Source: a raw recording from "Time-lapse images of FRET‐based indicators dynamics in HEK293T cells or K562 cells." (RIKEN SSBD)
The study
Clustered protocadherins are cell-surface adhesion proteins involved in neuronal self-recognition. The authors put a FRET donor or acceptor in the protocadherin ectodomain and test binding between cells, comparing original with optimized linkers and matched with mismatched protocadherin pairs.

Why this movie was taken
It is one of several one-minute recordings of the matched chimera pair with optimized linkers. Two separately transfected HEK293T populations were co-cultured and imaged live 24 h later. Both express mouse γB2 with EC2-EC3 from γA3, lacking the intracellular domain: one with the donor mTurquoise2 in EC1, the other with the acceptor Venus in EC5. Top panel, cyan: donor (405 nm excitation). Bottom, yellow: acceptor excited directly at 515 nm, not a FRET channel. Both show the same 27.6 x 7.2 µm field (0.046 µm per pixel) in one confocal plane. There are 60 frames, about 1.03 s apart, 0 to 61.0 s. Between frames 10 (9.2 s) and 11 (10.4 s), a 515 nm pulse was aimed at an undrawn 2.8 µm circle, centred about 39% from the left and 52% from the top of each panel, to bleach Venus. Images are lightly smoothed, with fixed contrast per channel and no drift or fading correction; the brightest donor pixels saturate.

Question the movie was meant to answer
When Venus is bleached at the contact, does donor intensity in that spot change or not, and how do both channels behave afterwards?

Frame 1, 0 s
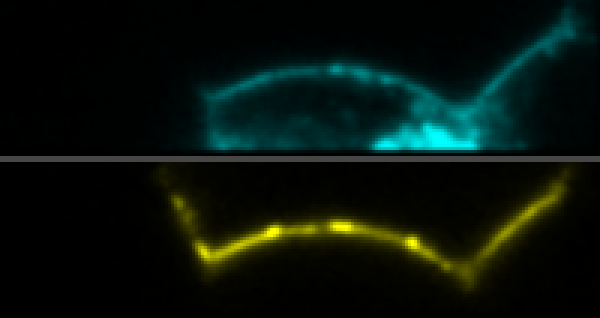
HEK293T cells from the two populations are pressed together, each presenting the same protocadherin chimera. Clustered protocadherins bind across a contact through antiparallel EC1-EC4 pairing, with EC2-EC3 largely setting specificity. In other work, these trans dimers combine with cis dimers into zipper-like arrays [PMC8901172], and γB4 lacking its intracellular domain, as here, forms ordered zigzags between HEK293 cells [PMC11830823]. In that head-to-tail arrangement, mTurquoise2 in one molecule's EC1 should lie near Venus in its partner's EC5, so the excited donor can lose energy to Venus. Destroying Venus tests this: if the pair was transferring energy, the donor should brighten where Venus is lost.

The contact is already established. Donor and acceptor follow the same arched membrane and the ascending stretch beyond the notch, as expected for matched proteins gathered at an interface. A donor-lined membrane also runs down from the notch, with much dimmer cytoplasm beyond it, so the ascending stretch may belong to a second donor cell. Venus is uneven, with dense patches suggesting local clusters; the one at the arch's crest coincides with a donor spot. The donor cell's side membrane lacks matching Venus, and Venus continues alone along the acceptor cell's other edge, so these are probably non-contact surfaces. The saturated donor pool inside its cell is probably protein in secretory or endosomal compartments, out of reach of partner Venus.

The bleach will target the arch's flank on the side-membrane corner. Overlap alone cannot prove FRET, so this frame supplies only the baseline.

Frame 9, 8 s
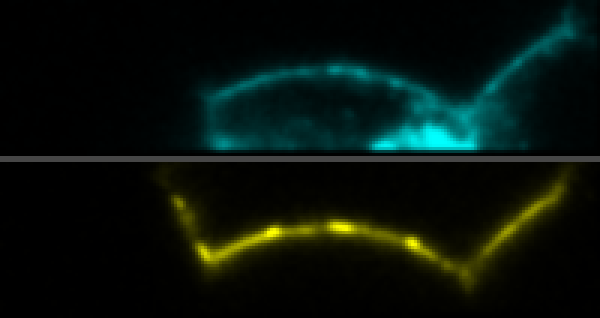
The contact holds steady over these eight seconds. Venus's dense patches keep their places along the arch, and the donor spot at the crest stays with its Venus patch. Protein at the interface is therefore hardly rearranging on this timescale. That fits trans-bound, clustered protocadherin, though slow membrane diffusion or crowding would look similar, and steady exchange of single molecules would not show.

One donor spot behaves differently. On the arch's flank nearer the notch, it slips roughly 0.5 µm toward the notch, nearly all of it between about 4 and 6 s, while the nearby Venus patch stays put. Because no Venus moves with it, it is probably a vesicle just under the donor cell's membrane or an unpaired donor cluster, rather than a bridged trans assembly. Some of the donor signal lining the contact may therefore have no partner.

On the flank to be bleached, donor stays level to within a couple of percent, while Venus fades by about 5%, as it does along the rest of the contact, probably from imaging. That gives a usable baseline for judging the donor after Venus is destroyed.

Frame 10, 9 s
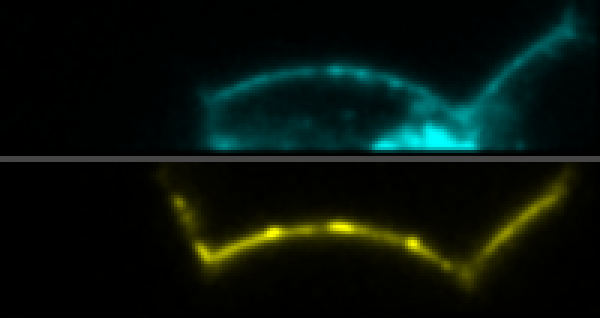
The contact did not visibly change in this last second before the bleach. Venus's dense patches and the donor spot at the arch's crest hold their places, and the donor spot that slipped earlier has now stopped, so its move was a brief excursion rather than steady flow along the membrane. Inside the donor cell, the faint donor material near the notch reshapes slightly. That is probably small movement of secretory or endosomal compartments, though it is close to frame-to-frame flicker.

This leaves the pre-bleach reference. On the target flank, the donor lines the membrane fairly evenly, while Venus has a dense patch at or just beyond the crest-side edge of the bleach circle. No equally distinct donor spot marks that patch, so it may hold excess unpaired Venus or donor dimmed by energy transfer. Because donor there is level and Venus fades only slowly with imaging, an abrupt donor rise coinciding with Venus loss would be hard to attribute to protein movement.

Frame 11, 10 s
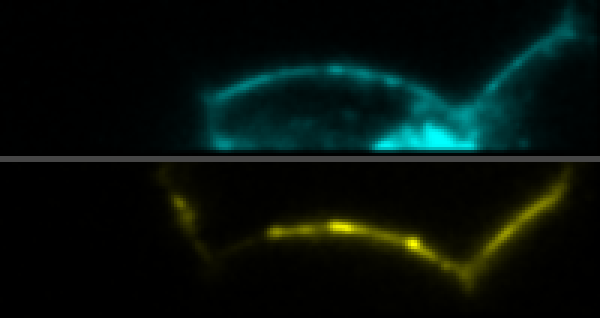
The bleach pulse has destroyed almost 90% of the Venus on the target flank, leaving a thin residue from the contact's corner to the dense patch nearer the crest. The donor membrane there brightens by about 17% in a single frame, well beyond its frame-to-frame variation of one or two percent and with no matching rise at the crest. That is the expected response if mTurquoise2 had been losing energy to Venus on partner molecules: bleaching should spare the protein, so the trans bonds probably persist while the excited donor emits more light. Donor protein is unlikely to have gathered along the whole flank in about a second, and the membrane keeps its shape.

Venus photoconverting to a donor-like species is another possibility, but the bleached part of the acceptor cell's free edge gains no donor signal. The pulse light could also brighten the donor directly: in other work CFP and Cerulean gained 10-15% under yellow-excitation light [PMC3072413]. The donor cell's side membrane, just outside the aimed circle, does not brighten, but that is only a partial control.

The dense Venus patch straddled the bleach boundary: its flank side is lost and its crest side survives. This sharp edge suggests little Venus mixed across it during the pulse. No hidden donor spot appears at the patch, where donor rises only in step with the Venus lost, so the patch probably holds extra Venus without extra paired donor.

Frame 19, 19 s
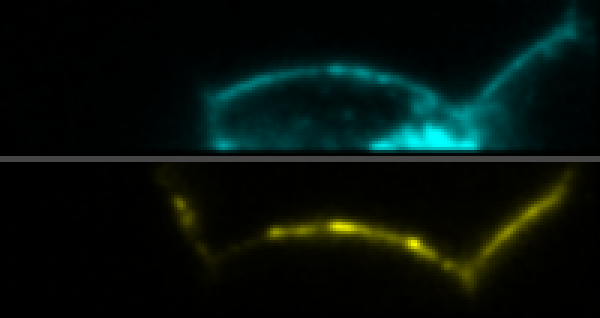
The contact keeps most of its bleached Venus in place over these nine seconds. On the flank, Venus climbs from about 11% to 13% of its earlier level in the first two or three seconds and then stops, slightly clearer at the corner and on the adjoining free edge, while the surviving patch keeps its abrupt border. Freely diffusing membrane proteins often refill a spot this size within seconds to tens of seconds, so these molecules are probably held back, by trans and cis binding or by crowding. The modest recovery at the corner probably comes from more mobile, unpaired Venus on the free edge.

The donor on the flank stays near its post-bleach level, about 17% above baseline, varying only with flicker. That persistence fits lasting relief from energy transfer.

The donor spot that slipped toward the notch moves back about 0.6 µm toward the crest, mostly by 13 s, while nearby Venus stays still. It therefore did not stop for good, and its back-and-forth motion suggests a tethered vesicle or a confined unpaired cluster.

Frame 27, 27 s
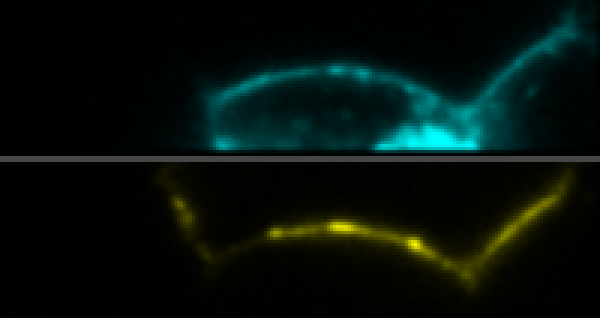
A donor-bearing structure travels along the contact without its Venus neighbours, which strengthens the case that it is not part of a bridged trans assembly. The donor spot that had been moving back and forth between crest and notch holds its place until about 22 s, then covers roughly 1.3 µm toward the notch by 25 s. It is now beside the dense Venus patch on that flank, which has not moved. A short run at about 0.4 µm/s would suit a motor-driven vesicle under the donor membrane, although diffusion of an unpaired cluster is possible. This run weakens my earlier suggestion of a tethered or confined structure. Two seconds beside the Venus patch are too brief to indicate capture.

Behind the ascending contact, a small donor spot appears abruptly at 27 s, probably a vesicle entering the confocal plane.

On the bleached flank, Venus gains no more and the surviving patch keeps its sharp border, so the interface protein remains largely immobile. The donor there holds at about 17% above baseline, still consistent with lasting relief from energy transfer.

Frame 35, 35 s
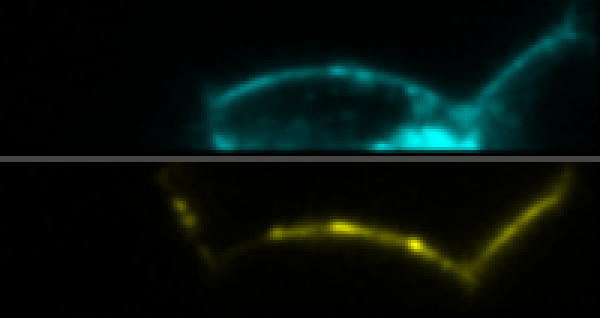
The traveling donor structure has stopped beside the dense Venus patch on the notch-side flank and remains there throughout these eight seconds. The brief overlap seen earlier has therefore become a sustained stay. This could be a docked vesicle or an unpaired donor cluster captured by partner Venus. However, the spot also paused earlier away from any dense patch, so the co-location does not prove binding.

Just notch-side of the crest, a second donor spot begins to swell into the donor cell from about 28 s, with no added Venus, probably a vesicle gathering or rising under the membrane. Behind the ascending contact, the small spot that had just appeared vanishes between 28 and 30 s, probably a vesicle leaving the confocal plane. The corner-side lobe of the saturated pool begins to fade, as expected for mobile secretory or endosomal compartments.

The interface changes far less. Bleached Venus shows no further recovery, and the surviving patch keeps its sharp border 25 s after the pulse, so most of this protein is probably held in place. Donor on that flank shows no selective decline, consistent with transfer staying relieved while bleached Venus is not replaced.

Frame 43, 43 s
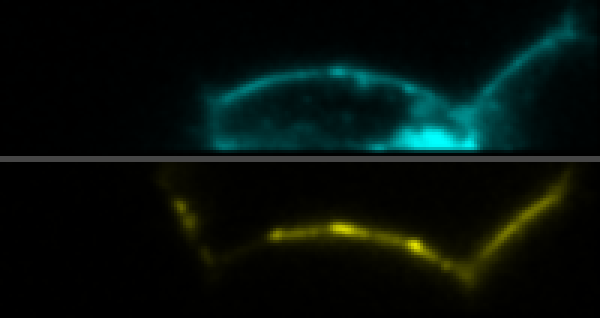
The contact still holds its protein in place 33 s after the pulse, although the arch itself has begun to sink into the donor cell, by just under 0.1 µm. Donor and Venus membranes shift together while the ascending stretch stays put, as expected if the two cells remain attached there and the acceptor cell pushes in or the donor cell yields. The surviving Venus patch keeps its abrupt border, and the bleached flank gains no signal. Venus elsewhere has faded by some 15% or more since the pulse began the comparison, probably from imaging, which could mask a very slow return. Donor on that flank is still well above its pre-bleach level, with perhaps the first sign of decline after 41 s.

The donor structure that travelled earlier stays beside the dense Venus patch, now for about 18 s. The longer stay favours docking or capture over chance passage, without telling the two apart. The spot nearer the crest keeps swelling into the donor cell, without Venus.

Inside the donor cell, a bright spot at the base of the side membrane fades, mostly between 36 and 41 s, and the material near the notch reshapes. These are probably endosomal or secretory compartments moving through the confocal plane, so the cell keeps trafficking donor protein while the interface stays nearly fixed.

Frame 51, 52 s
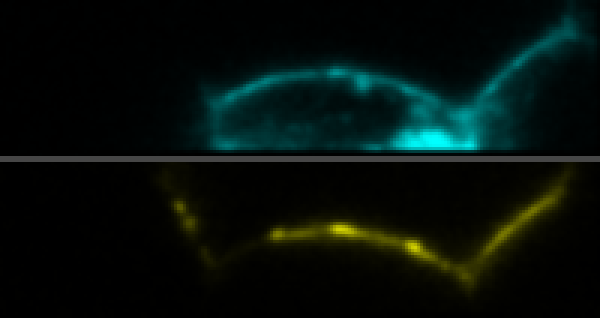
The interface still holds most of its protein in place 42 s after the pulse, while donor structures near it continue to change. On the bleached flank, Venus remains a faint trace and the surviving patch keeps its border. Donor there slips from about 18% to about 13% above its pre-bleach level, while the neighbouring contact does not fall. Since Venus has not returned, restored energy transfer is unlikely; the arch, now displaced about 0.13 µm into the donor cell, may be tilting, or some donor may be leaving or bleaching.

The donor structure that had stopped beside the notch-side Venus patch stays there, dimming briefly around 46 to 47 s but keeping its position. This brief dimming is more likely flicker or a focus shift than release of cargo, so docking and capture by partner Venus both remain possible.

Just notch-side of the crest, the other donor spot becomes rounder and clearer, swelling steadily and bulging into the donor cell. No Venus accompanies it, so it is probably a donor-cell vesicle at the membrane. Its direction of traffic, exocytic or endocytic, remains unresolved.

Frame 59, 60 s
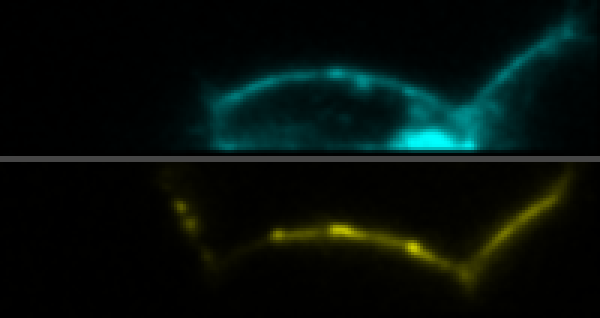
The contact ends the movie with its interface protein still largely in place. About 50 s after the pulse, the bleached flank carries only a faint Venus trace, and the surviving patch keeps its border. Donor on that flank is about 11% above its pre-bleach level, down from about 18%, while the neighbouring contact has crept up, perhaps because its own Venus has faded with imaging. Part of the rise therefore persists, still consistent with relief from energy transfer between bound partners. The decline is not explained by returning Venus. Slow Venus return suggests restrained protein, but does not by itself prove trans binding.

The arch has now sunk about 0.17 µm into the donor cell, with both membranes moving together and the ascending stretch unmoved, so the contact yields locally without parting.

The donor spot beside the notch-side Venus patch is still there, now for about 35 s since it arrived. Such a long stay beside unmoving Venus favours docking or capture by partner Venus, without separating them. The donor spot just notch-side of the crest has stopped growing and stays put. It shows no clear release or internalization.

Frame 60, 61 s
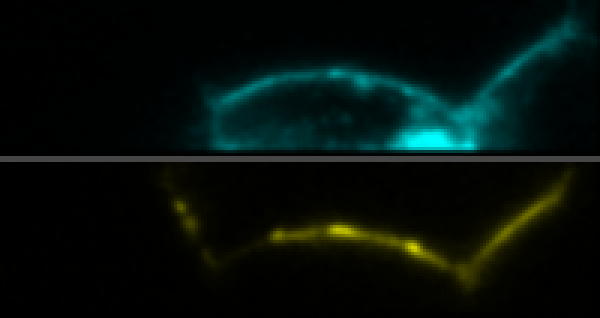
The contact did not visibly change in this last second. The donor spot stays beside the notch-side Venus patch, and the one nearer the crest remains at the membrane. Donor material near the notch reshapes slightly, no more than frame-to-frame flicker.

About 51 s after the pulse, the bleached flank still carries only a thin Venus trace, and the surviving patch still marks its border. Donor there remains about 11% above its pre-bleach level, after slipping from about 18% over the last twenty seconds. Taken together, the abrupt donor rise after Venus loss fits energy transfer between bound partners, and the slow return of Venus fits protein held at the interface. This single recording cannot exclude photoconversion, direct brightening of the donor by the pulse, or crowding; the mismatched pair is the stronger test.

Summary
HEK293T cells from two populations present the same protocadherin chimera across a shared contact. In the expected antiparallel trans dimer, mTurquoise2 in one EC1 lies near Venus in the partner's EC5, so bound pairs can transfer energy. From 0 to 9 s, both proteins lined the arched contact and the ascending stretch, and the dense Venus patches barely moved. Between 9.2 and 10.4 s, the pulse destroyed almost 90% of Venus on the corner-side flank, and donor membrane there brightened by about 17%. Through 61 s, Venus there never exceeded about 13% of its earlier level and the surviving patch kept its border; donor held until about 41 s, then slipped to about 11% above baseline. Venus elsewhere faded by a fifth or more, probably from imaging. The interface therefore behaved as a slowly exchanging assembly. Trans and cis binding may restrain the protein, but Venus also returned slowly in a mismatched recording, so slow return is not specific evidence of binding. From about 30 s the arch sank some 0.17 µm into the donor cell, both membranes together, while the ascending stretch stayed still. Donor structures were livelier: one ran about 1.3 µm toward the notch between 22 and 25 s, and another swelled at the membrane from 28 to about 51 s.

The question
Yes, donor rises. On the bleached flank it jumps about 17% in the first frame after the pulse, against frame-to-frame variation of one or two percent, with little change at the crest. This fits relief from energy transfer between bound partners, with an apparent efficiency near 15% averaged over all donor there. Three other matched recordings rise by about 12 to 25%. In a mismatched recording with similar Venus loss, donor changes by only one or two percent, within its flicker, which argues against photoconverted Venus or direct brightening of the donor by the pulse, a known artefact for other cyan proteins [PMC3072413]. Afterwards Venus stays a faint trace. Donor keeps its rise for about 30 s, then loses roughly a third of it by 61 s while the neighbouring contact does not fall. Returning Venus cannot explain this; membrane movement, donor loss or local donor bleaching could. One mismatched recording is a thin control, and more are needed.

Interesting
1. Dense Venus patches persist for a minute, but only the crest patch has a matching donor spot from the start. Where the pulse cut through the corner-side patch, no hidden donor spot appeared, so that patch probably holds extra Venus clustered in cis without extra paired donor. The persistence is clear, the cause uncertain. Bleaching a whole patch and cis-interface mutants would test clustering.

2. A donor structure moves along the contact without Venus, then stays beside the notch-side patch from 25 s to the end. It may be a docking vesicle or a captured unpaired cluster. The run and the stay are fairly certain, its identity is not. Vesicle markers, a pH-sensitive tag and nocodazole would help.

3. The saturated donor pool loses a distinct corner-side lobe between about 27 and 52 s, while its core and the ascending membrane hardly fade. General donor bleaching is therefore unlikely, and the compartment probably left the plane or the field. The loss is clear, the route is not. Unsaturated z-stacks with Golgi and endosome markers would show it.

